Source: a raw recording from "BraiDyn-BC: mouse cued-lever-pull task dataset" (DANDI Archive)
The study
Water-restricted, head-fixed mice learned over 15 sessions to pull a lever with the right forelimb within 1 s of a tone and hold it for a water drop, during wide-field calcium imaging of the dorsal cortex.

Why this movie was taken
It is one of many recordings (25 mice), not chosen for what it shows. Male VGluT1-Cre::Ai162 mouse VG1-GC#124, 116 days old, awake, training day 11. GCaMP6s in excitatory neurons reports population calcium, not single cells, through intact skull. Olfactory bulbs top, visual cortex bottom, left hemisphere left; the picture may be rotated or mirrored. Left panel: blue-excited fluorescence, fixed contrast. Right panel: blue minus violet dF/F, brighter = more active, against each pixel's 25th percentile in this clip, -3.9% (black) to +19.5% (white); some blood-flow signal remains on vessels. 199 frames, 0 to 59.4 s, about 0.3 s each (9 raw frames averaged), so faster changes are blurred. Scale not recorded. Tones (0.2 s): 3.8, 18.7 s (successful pulls) and 49.0 s (pull too short, no water). Water: 4.3, 19.2 s. Main pulling bouts: 4.2-11.5, 19.2-23.3, 25.5-27.0, 32.4-33.5, 49.3-51.6, 54.2-55.3 s, plus shorter ones. Main licking: 3.9-11.4, 14.5-16.1, 18.0-23.2, 25.5-26.8, 49.3-50.7 s.

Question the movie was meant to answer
Does activity across the dorsal cortex change around tones, lever pulls, licking and water, and if so where and when?

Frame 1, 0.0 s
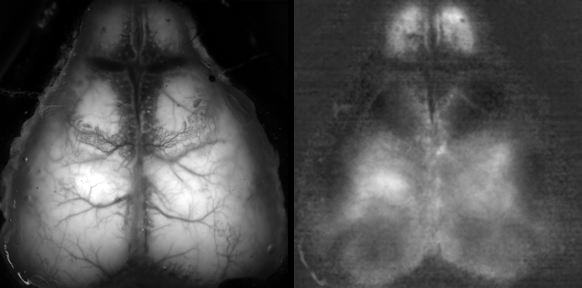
Excitatory neurons across both cortical hemispheres and the olfactory bulbs carry GCaMP6s here, so each spot reports the summed calcium of many cells and their processes, probably weighted to the upper layers. In other mouse work, frontal motor areas plan and drive limb and tongue movements, somatosensory areas behind and lateral to them receive touch and body-position signals, and visual and retrosplenial cortex lie farther back. Because limb pathways cross, a right-forelimb pull should engage the left hemisphere most, while licking should recruit both sides. The recording asks how tone, pull, lick and water reshape this activity in a mouse with ten sessions of training behind it.

The cortex is already active 3.8 s before the first tone, and a brief uncued lever pull is recorded at this moment, with no licking. Both olfactory bulbs are strongly active, possibly following sniffing. Central-to-posterior cortex is raised on both sides, with a stronger focus on the left (about 15% against 11%), probably in trunk or hindlimb somatosensory or neighbouring parietal cortex. Anterior frontal cortex sits near its low level, and the centres of the visual areas are less active than their surroundings. The tail of a right-limb movement and its posture probably explains this pattern, although its start lies before the recording. The midline signal follows the large sinus, so it may be partly blood flow.

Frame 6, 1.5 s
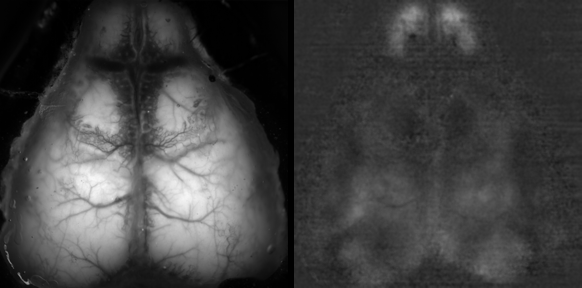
The cortex is settling out of the active state that accompanied the brief uncued pull at 0.0 s. The left somatosensory/parietal focus rises slightly at 0.3 s, then fades with the matching region on the right, and both are down to about 3% by 1.5 s. A fall over about a second fits neurons that have largely stopped firing together while calcium is cleared and GCaMP6s slowly releases it, so firing probably dropped before the signal did. The end of that movement, with falling body feedback, is the simplest cause, and a drop in arousal could contribute.

The decline is uneven. The midline signal weakens early, by 0.6 s, while faint patches around the visual areas on both sides outlast the central activity. The olfactory bulbs dim only partly, suggesting a separate drive, perhaps continued sniffing. Frontal cortex stays low, with no sign of pull preparation 2.3 s before the tone. The thin dark line emerging on the left follows a vessel, so it is probably residual blood signal.

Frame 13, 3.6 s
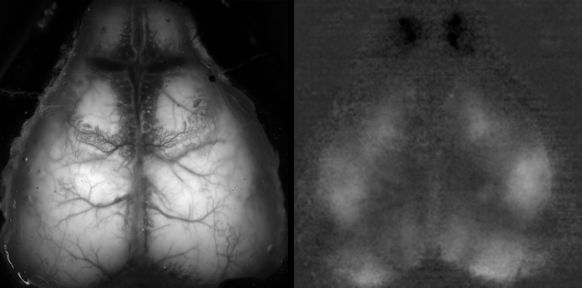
The cortex moves into a new, largely symmetric active state before the first tone, so no cue can have triggered it. Posterior visual cortex leads: patches on both sides strengthen by 1.8 s, more broadly on the right. Paired frontal and lateral regions emerge faintly by 2.1 s, then the lateral pair rises most steeply from 2.4 to 3.6 s, ending strongest on the right. The lateral regions are probably whisker somatosensory cortex and the frontal ones motor cortex. In other mouse work these areas are reciprocally connected and active together during whisking, so unlisted whisker or facial movement is a plausible cause; rising arousal or anticipation could also contribute. The missing left bias argues against a specific right-forelimb command.

Posterior midline cortex, probably retrosplenial, joins weakly by 3.6 s. The olfactory bulbs instead fall below their reference level, so their drive is separate from the cortical rise. Because whisking and sniffing often go together in mice, this fall makes whisking less certain, although slow bulb signals, including residual blood flow, need not track individual sniffs.

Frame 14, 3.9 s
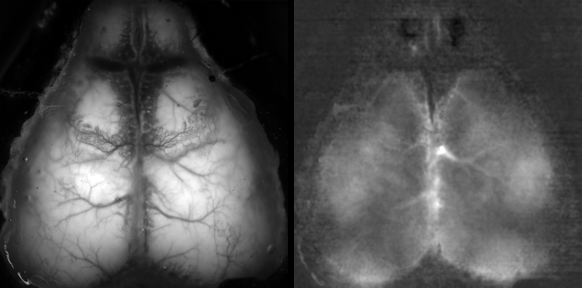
As the first tone ends and licking starts, the cortex adds a broad rise on both sides to its separate active patches. The low areas between patches climb most, including medial frontal, central and midline cortex (from about 2-4% to 5-9%), while the right lateral focus and the visual patches also rise a little and merely stand out less. Neurons across the dorsal cortex are therefore joining those already active, probably with the start of licking, arousal or the tone. Because the rise is bilateral, with no clear left forelimb focus, a specific pull command is not yet evident, though the pull is only about 0.3 s away.

The sharpest change is vascular: the midline sinus and its joining veins brighten abruptly, most at one right-side junction, while the sinus's frontal stretch darkens. Blood-flow responses to neural activity usually take about a second. In other awake mice, large draining veins lose blood at locomotion onset, before cortical vessels fill (PMC11931294), and less blood would absorb less light, so a similar venous change as the mouse starts to move is likely here. That may also contribute to the diffuse rise and the olfactory bulbs' partial recovery.

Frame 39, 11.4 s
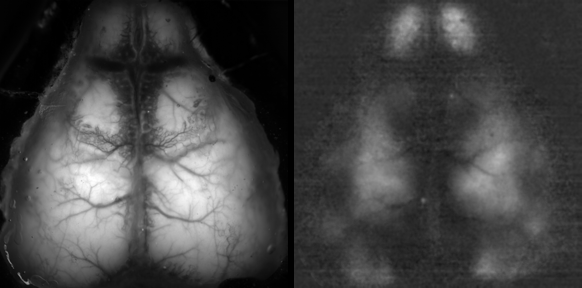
The mouse's first rewarded pull recruits sensorimotor cortex on both sides, and a smaller part stays active while pulling and licking continue. By 4.5-4.8 s, within 0.6 s of pull onset and 0.5 s of water, central-lateral cortex is at its peak, probably limb and orofacial somatosensory and adjoining motor areas. Movement commands, touch feedback, licking and reward overlap too closely to separate. The right side is stronger, so the expected left forelimb bias is missing; bilateral movement or a mirrored picture could explain this. Paired medial frontal patches stay comparatively low.

The peak subsides by 6.3 s, leaving a posterior-medial pair, probably hindlimb/trunk cortex, and a focus in front of each member, consistent with continuing body and limb feedback. Activity is not steady within this bout: the front focus is as strong on the left as on the right until about 9.3 s, then the left fades to about 5-6% while the right climbs to 11% by 10.8-11.1 s, although the licking and pulling continue. A shift in posture or in which limb is loaded could cause this. Visual patches weaken overall.

The olfactory bulbs climb separately, strongest around 8.1-9.3 s while licking continues, possibly with sniffing. The sinus signal repeatedly appears and vanishes, supporting a vascular origin.

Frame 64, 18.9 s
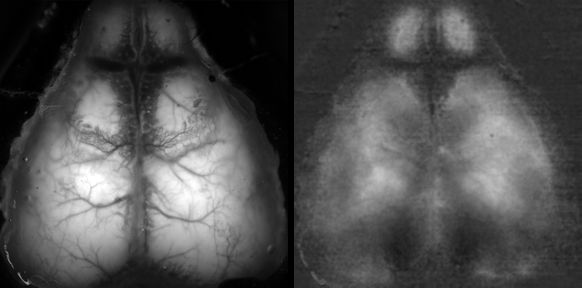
As the first pulling bout ends, the sensorimotor cortex loses its sustained activity. Its central pair weakens by 12.6 s, consistent with falling movement drive and feedback. At 13.8-14.1 s, probable whisker cortex is active on both sides and the olfactory bulbs are low, repeating the 3.6 s pattern without a tone. This supports a recurring spontaneous or facial-movement state.

A short uncued pull (14.4-14.8 s) and an unrewarded licking bout then accompany broad activation from 14.7 s, strongest in the posterior-medial somatosensory pair at 15.0 s. Neither tone nor water is needed for a widespread response, but pulling and licking cannot be separated here. Anterolateral frontal cortex, probably partly orofacial, is low at 13.8 and 17.7 s but raised at 15.0 and 18.9 s, during licking.

Cortex is near-quiet at 17.1-17.7 s. It rises again at 18.0 s, as licking resumes, and limb and trunk areas already reach about 8-9% by 18.3 s, before the second tone at 18.7 s. Activity keeps growing to 18.9 s, just before the pull, nearly equal on the two sides, with medial visual areas low. The rise therefore began without the tone, and licking or self-started movement is its likelier source.

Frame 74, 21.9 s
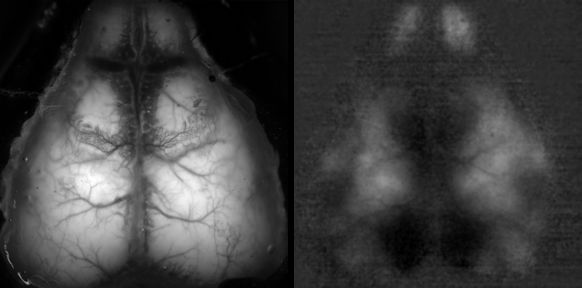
The second rewarded pull adds a frontal-weighted burst to sensorimotor activity that had been building with licking, and a smaller sustained response follows. At 19.2-19.5 s, as pull and water begin, excitatory populations in anterolateral frontal (about 10%) and central sensorimotor cortex (about 11-13%) peak on both sides, probably combining limb and tongue commands, touch feedback and reward. Paired medial frontal patches again stay lower.

Frontal activity drops sharply between 19.8 and 20.4 s although pulling and licking continue, so it does not simply track ongoing movement. The posterior-medial somatosensory pair persists, consistent with continuing body feedback. At 20.4-21.0 s the left members of both the forelimb and posterior-medial regions exceed the right by 2-3 percentage points, fitting a right-limb pull, but by 21.9 s activity is broader on the right. Medial visual and frontal areas fall lowest.

The olfactory bulbs drop from 8% at 19.2 s to near zero by 19.8 s, then recover by 20.7-21.3 s, perhaps because sniffing pauses around water delivery. The sinus flash and later dark vessels suggest venous effects contribute.

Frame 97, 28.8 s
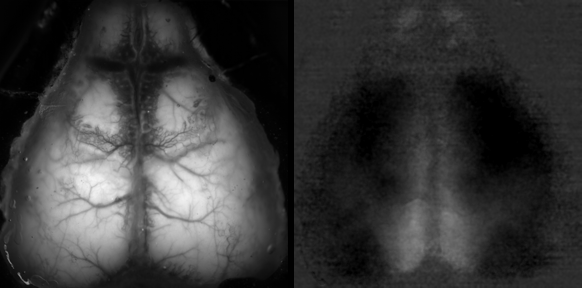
The sensorimotor cortex switches off, on and off again as the mouse stops, moves without a cue and stops. The posterior-medial somatosensory pair persists, rebounding to about 8% on the left at 23.7 s, 0.4 s after pulling ends, then fades to its low level by 25.2 s. From 25.8 s, during a pull with licking, that pair and anterolateral frontal cortex are active again. With no tone or water, movement, arousal or self-initiated seeking is enough. The left focus is stronger at 23.1-24.0 s and at 25.8-26.7 s, modestly favouring right-limb involvement. Activity peaks at 27.3 s and is still broad at 27.6 s, 0.6 s after the main pull, and stronger laterally, so facial or postural drive may join lingering calcium.

By 28.8 s the pattern has inverted: posterior midline cortex, probably retrosplenial, is raised while frontal-lateral cortex falls well below reference, most on the right. In other mouse work, retrosplenial and sensorimotor activity can alternate with behavioural state; here a shift to quiet wakefulness is plausible, perhaps with residual blood signal deepening the trough. The olfactory bulbs peak separately during the 24.3-24.9 s lull.

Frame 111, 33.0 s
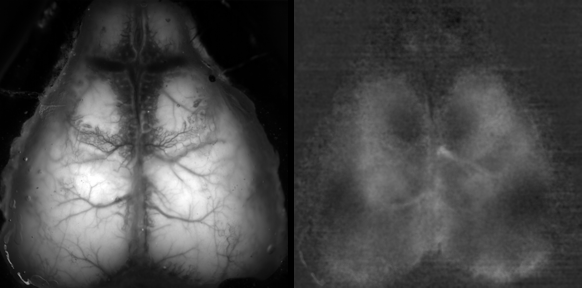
The cortex leaves a midline-dominated quiet pattern for two uncued pulls, returning to it in between. Probable retrosplenial activity fades as a short pull with brief licking begins at 29.4 s, and a bilateral anterolateral band, probably orofacial and neighbouring motor and somatosensory cortex, rises from 29.4 s to about 2-4% by 30.3 s while midline and posterior cortex fall low. The limb and tongue movement probably drives this band. All is quiet by 30.9 s, then a weaker medial-high, lateral-low pattern returns at 31.2-31.5 s with no pull or lick recorded, which fits a return to quiet wakefulness.

At the next pull's onset, 32.4 s, sensorimotor cortex is still low, so no preparatory rise is evident, though slow GCaMP6s and averaging could hide a brief one. By 33.0 s it is broadly active on both sides, while medial frontal patches lag. Licking accompanies this pull from 32.5 s, so limb, tongue, posture and arousal cannot be separated. The left forelimb region leads slightly, about 4 against 2% at 32.7 s. Veins brighten at 32.4 s, before most of this rise, favouring a venous change at movement onset over a delayed blood-flow response to it.

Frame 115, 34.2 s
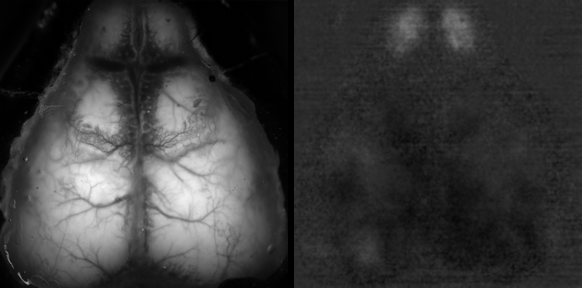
The uncued pull ends and sensorimotor cortex shuts down with it. At 33.3 s, the broad onset response has narrowed to anterolateral frontal cortex and the posterior-medial somatosensory pair on both sides, while medial frontal cortex stays lower, probably reflecting limb and postural commands plus body feedback. Limb cortex reaches its peak at 33.6 s (about 7-8%), just after the pull stops, then roughly halves by 33.9 s and is almost gone by 34.2 s. No sustained component outlasts this short pull, consistent with continuing movement and licking maintaining it in the rewarded bouts; licking here stopped at 33.2 s. The drop is quick for GCaMP6s, so firing probably fell sharply around the end of the pull, or residual blood signal deepens the decline.

Right visual cortex dips lowest at 33.9 s, while a small left visual patch lingers. The olfactory bulbs start rising at 33.3 s and are strong by 33.6-33.9 s, perhaps as sniffing resumes. Their low signal early in an unrewarded pull weakens my earlier suggestion that water delivery caused the bulb collapse.

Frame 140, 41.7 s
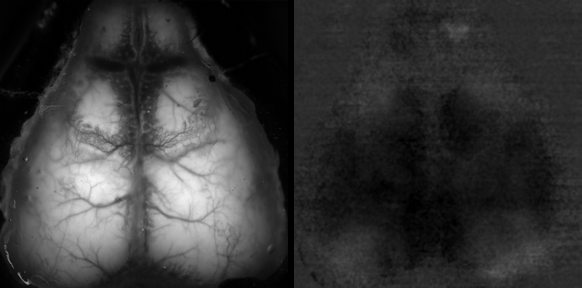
Three very brief uncued pulls (36.3, 39.0 and 40.6-40.8 s), without licking, punctuate a quiet cortex that otherwise keeps reorganising at low amplitude. Probable retrosplenial cortex rises on both sides at 35.4 s while lateral somatosensory areas sink below reference. By 36.6 s, just after the first pull, this has reversed, with forelimb and posterior-medial somatosensory cortex weakly raised, most in the left forelimb region. A left lateral focus, possibly whisker cortex, lingers at 37.8 s. With the second pull, at 39.0-39.3 s, activity is faint and mostly medial frontal.

The medial pattern is strongest at 39.9-40.2 s, with medial frontal cortex included. In other mouse work these midline areas are strongly interconnected and co-active at rest, so a recurring internal network state is plausible. The third pull then gives the cleanest crossed response so far: at 40.8 s the left forelimb region reaches about 5% while the right stays near 0.5%, as expected for right-limb command and feedback without licking. By 41.7 s the midline is low and posterior visual areas are slightly raised, more on the right.

The olfactory bulbs are low at both retrosplenial peaks, but also at 37.8 s, so the link is loose.

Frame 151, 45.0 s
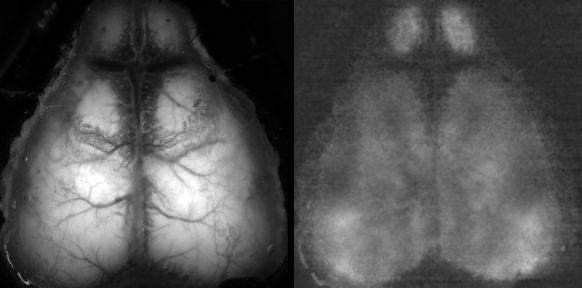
The cortex swings between a midline state and a brief somatosensory response to a pull, then enters a broad active state as the mouse licks, 4 s before the next tone. Medial frontal cortex rises on both sides by 42.3 s and posterior visual areas join by 42.6-42.9 s, while the posterior-medial somatosensory pair stays low. A brief uncued pull at 42.9 s is followed at 43.2 s by raised limb cortex on both sides, more in the left forelimb region (about 5 against 3%), as right-limb feedback predicts. The midline pattern then returns, strongest at 44.1-44.4 s, and the pair sinks well below reference. The same pair stays active during pulling and licking, so its troughs probably mark reduced body feedback in quiet wakefulness, though residual blood signal may deepen them.

Posterior-lateral cortex lifts first, at 44.7 s, before any recorded contact. By 45.0 s, as brief licking and a short pull begin, nearly all dorsal cortex is raised, most in lateral and posterior visual areas on both sides. Midline and somatosensory areas are now active together, so their opposition is not fixed. Arousal rising just ahead of movement is plausible. The olfactory bulbs, lowest at 42.0-42.9 s, become strong at the same time, perhaps with sniffing.

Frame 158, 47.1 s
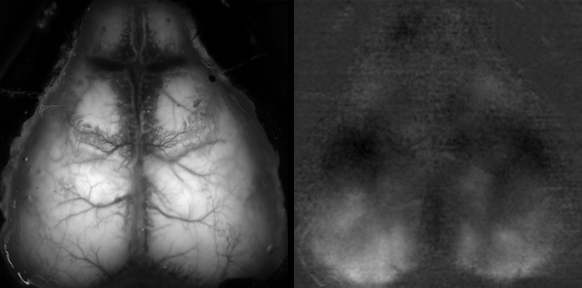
A very short uncued pull (45.1 s) with brief licking (45.0-45.2 s) is followed by a large burst of sensorimotor activity, which then collapses from front to back. By 45.3 s frontal and central cortex have risen on both sides. From 45.6 s the posterior-medial somatosensory pair stands out, reaching about 15% on the left and 18% on the right at 45.9 s, and on the right activity also extends forward and laterally, probably into forelimb cortex. So large and right-weighted a response to so brief a right-limb contact suggests a wider postural or body movement around it, with arousal driving the broader rise.

Frontal cortex has dropped by 46.2 s while the pair remains strong, consistent with body feedback outlasting movement drive; the pair then fades through 46.8 s. Posterior visual cortex, raised before the burst, is strongest at 46.2-46.5 s (up to about 17%) and is the main area still active at 47.1 s. In other mouse work, arousal and movement modulate visual cortex without a visual cue. Lateral somatosensory cortex sinks below reference, from reduced firing or a delayed blood-flow response.

The olfactory bulbs peak around 45.9-46.2 s and collapse by 47.1 s, perhaps as sniffing changes.

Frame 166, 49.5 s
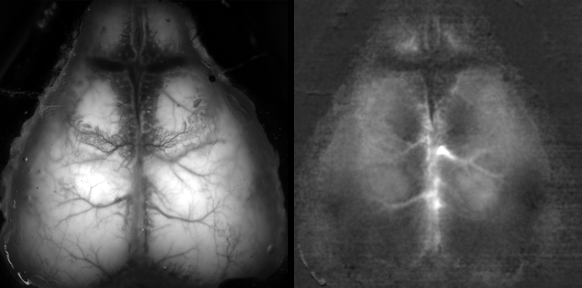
Sensorimotor cortex goes from near-quiet to pull-related activity around the third tone. Visual activity fades first, leaving a posterior-medial pair, probably retrosplenial and adjoining medial visual cortex, at 48.0-48.3 s. By 48.6 s only a weak right-sided somatosensory focus stands out, with no broad preparatory rise.

At 49.2 s, just after tone onset, cortex is still mostly low, so the tone alone evokes little here; auditory cortex may lie beyond the lateral edge. By 49.5 s, 0.2 s into pulling and licking, anterolateral frontal cortex and the posterior-medial somatosensory pair are active on both sides, while medial frontal and visual areas stay lower. No licking preceded this tone, and no water came, so movement commands and touch feedback probably dominate over reward. A left forelimb bias is not evident.

The sinus and veins brighten by 49.2 s, as movement starts and before most of the cortical rise, again favouring a venous change at movement onset. The olfactory bulbs, lowest at 48.0-48.3 s, are slightly raised at 49.5 s.

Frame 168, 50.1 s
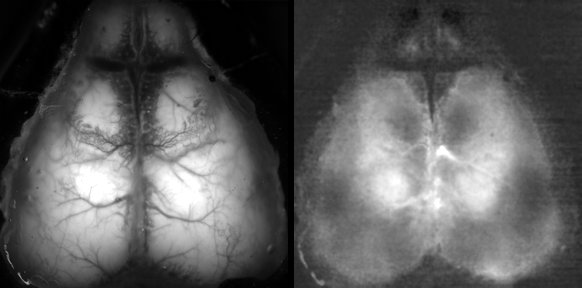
The unrewarded pull now drives the same kind of broad sensorimotor burst as the rewarded ones, so water is not needed for it; command, touch feedback, licking and perhaps expectation of reward could suffice. The posterior-medial somatosensory pair rises steeply by 49.8 s, alongside anterolateral frontal cortex on both sides, and stays strongest at 50.1 s (about 17% on each side). Its left member is the more compact focus and its right the broader, so right-forelimb bias remains unclear.

Activity also spreads backward: probable retrosplenial cortex is already near 8% at 49.8 s and 11% at 50.1 s, although the bright sinus beside it makes its size uncertain, and posterolateral visual areas rise over the same interval, consistent with arousal joining movement. Medial frontal cortex, medial visual cortex and a lateral zone, probably whisker cortex, lag on both sides, so the response is not uniform. The side veins fade relative to cortex as it brightens, again separating their early flash from neural activity.

The anterior olfactory bulbs fall below reference by 49.8 s, a smaller dip than in the second rewarded pull.

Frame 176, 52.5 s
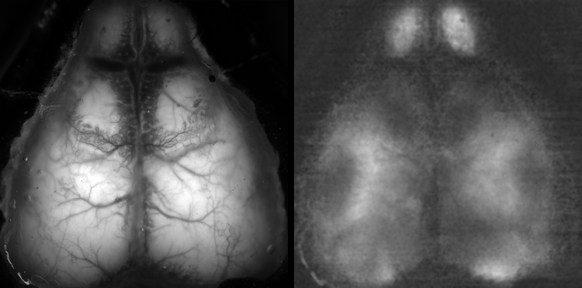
Sensorimotor cortex reaches its strongest activity of this pull, then winds down from frontal and midline areas outward. Limb and trunk cortex stays near 15-19% on both sides from 50.1 to 51.6 s, with the left slightly ahead between 50.7 and 51.3 s. That lead fits right-forelimb command and feedback, but it is already present while licking continues at 50.7 s, so it cannot be tied to licking ending, and it is small beside the bilateral response.

By 51.6 s, as pulling ends, activity has also shifted laterally and forward on the right, so limb repositioning or facial movement may be joining in. Frontal activity has fallen from about 11 to 4% by 52.2 s, while lateral somatosensory bands outlast the pull to 52.5 s, bordering quieter zones that are probably whisker cortex. Continuing feedback and slow calcium clearance could both contribute. Posterior visual edges also persist.

The olfactory bulbs recover gradually from 50.4 s, before pulling ends, and are strong by 51.9-52.2 s, perhaps as sniffing resumes after licking.

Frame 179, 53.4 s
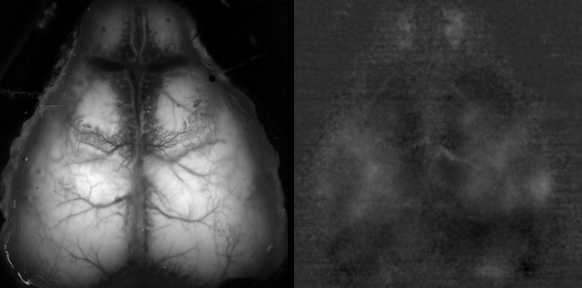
Sensorimotor cortex completes its shutdown after the unrewarded pull. Limb somatosensory activity declines steadily from 52.2 s, falling on both sides from about 10-12% at 52.5 s to 3% at 53.4 s, a course that slow calcium clearance with waning posture or feedback could produce. The posterior end of the left lateral band behaves differently, holding at 9-10% to 52.8 s before dropping steeply, so this parietal or posterior somatosensory patch probably keeps its own drive for over a second after pulling ended. Right medial visual cortex sinks below reference, where a delayed blood-flow response may deepen the trough.

The olfactory bulbs stay strong to 52.8 s and then collapse while the cortex is still fading, so a shared drop in arousal, with less sniffing, is plausible here, although the two have often moved apart.

A small right lateral focus appears at 53.4 s, probably in posterior whisker or neighbouring auditory cortex, perhaps from a whisker touch or twitch. Frontal cortex remains low 0.8 s before the next pull, so no preparation is evident yet.

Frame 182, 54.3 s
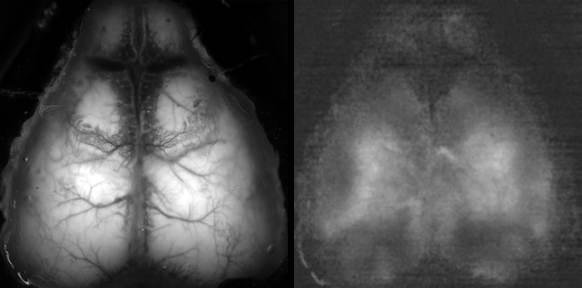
The mouse starts another uncued pull, and sensorimotor cortex switches on in both hemispheres around its onset at 54.2 s. Central and lateral areas begin lifting weakly at 53.7 s, rise clearly in the 54.0 s frame, which spans the onset, and are strongly active by 54.3 s, probably limb and trunk somatosensory cortex with adjoining motor areas. Unlike the 32.4 s pull, a small rise seems to precede this one, so self-initiated preparation or a postural adjustment is plausible. In other mice making self-initiated lever pulls, limb somatosensory cortex was generally the most informative area about the upcoming pull (PMC9671502). With no tone or licking, movement and arousal probably suffice. The two sides are similar, with no left bias at onset.

Anterior frontal cortex rises less, and medial visual areas and the left whisker zone lag, while probable retrosplenial cortex joins moderately by 54.0 s. The small right lateral focus stands out most at 53.7 s and is then absorbed as activity grows around it, so it began under a separate drive, perhaps whisker touch.

Veins brighten at 54.0 s together with cortex, giving no clear vascular lead this time. The olfactory bulbs, lowest at 53.7 s, recover only partly.

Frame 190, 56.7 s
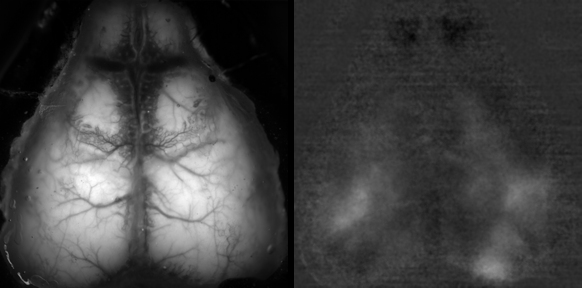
The uncued pull reaches its full sensorimotor response, then activity withdraws from frontal and midline cortex into posterior-lateral areas. At 54.6-54.9 s limb and trunk cortex is strongly active on both sides (about 13-16%), and paired stripes beside the midline, probably retrosplenial, peak at 54.9 s and then fade by 55.5 s. Frontal cortex, low throughout, has already dropped by 55.2 s, while central somatosensory activity outlasts the pull to 55.8 s, suggesting body feedback outlives movement drive, with slow calcium clearance contributing. By 56.4 s most of it is gone.

A left band between the probable whisker and visual areas is as strong as limb cortex at 54.9-55.2 s and remains at 56.7 s, when a right lateral focus and right posterior visual cortex also stand out. With no pull or lick recorded between 55.3 and 57.0 s, whisker touch, posture or lingering arousal could drive these local residues.

The olfactory bulbs surge during the pull, peak at 55.2-55.5 s and fall below reference by 56.7 s, perhaps as a sniffing bout ends. The sinus darkens after the burst, consistent with a delayed blood-flow response.

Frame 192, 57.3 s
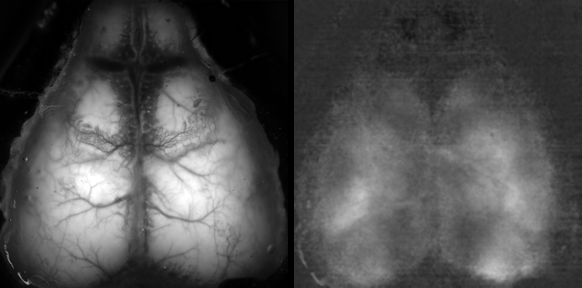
A short uncued pull (57.0-57.5 s), without tone or licking, brings the cortex back into a broad active state. A weak rise reaches frontal and central areas on both sides in the 57.0 s frame, which spans its start. By 57.3 s lateral somatosensory cortex is clearly active in both hemispheres, more extensively on the right, while frontal cortex rises only modestly. The local residues at 56.7 s are not replaced: the left band and right lateral focus persist as activity grows around and in front of them, and posterior visual activity widens on the right and appears on the left. Midline and medial visual areas lag.

The right-sided weight is not what a right-limb pull alone predicts, so bracing by the other forelimb, posture or facial movement probably joins in, with arousal. Side veins, especially on the right, flash at 57.0 s and fade as cortex brightens, again suggesting a venous change at movement onset rather than a delayed blood-flow response. The olfactory bulbs stay low, recovering only slightly by 57.3 s.

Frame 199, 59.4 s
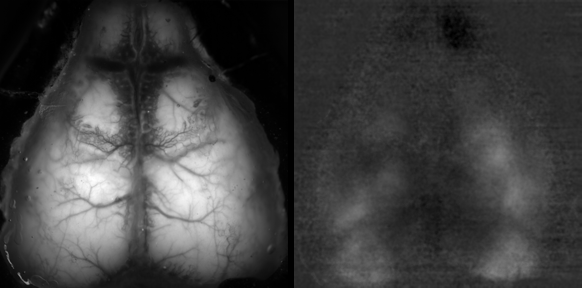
The short uncued pull ends at 57.5 s, and limb and trunk somatosensory cortex peaks on both sides at 57.6-57.9 s, then dissolves without a tone or lick. Probable whisker zones stay quieter than the cortex around them, and the olfactory bulbs rise to a peak at 57.9-58.2 s, so limb movement and posture, with arousal and sniffing, fit this burst better than whisking. Midline and frontal areas fade first.

By 58.2 s activity concentrates in a right focus, probably forelimb cortex, which peaks at about 13% some 0.7 s after the pull, perhaps from left-paw feedback if the picture is not mirrored. It fades slowly through 59.4 s alongside the left band and posterior visual patches, consistent with weak continuing drive plus calcium clearance. The bulbs fall, the right one below reference.

Across the recording, sensorimotor activity follows pulling and licking more reliably than tone or water. Most large bursts away from a rewarded trial also coincide with a pull or licking, even a brief one, but their size varies widely, so the wider body movement and arousal around each contact must matter too.

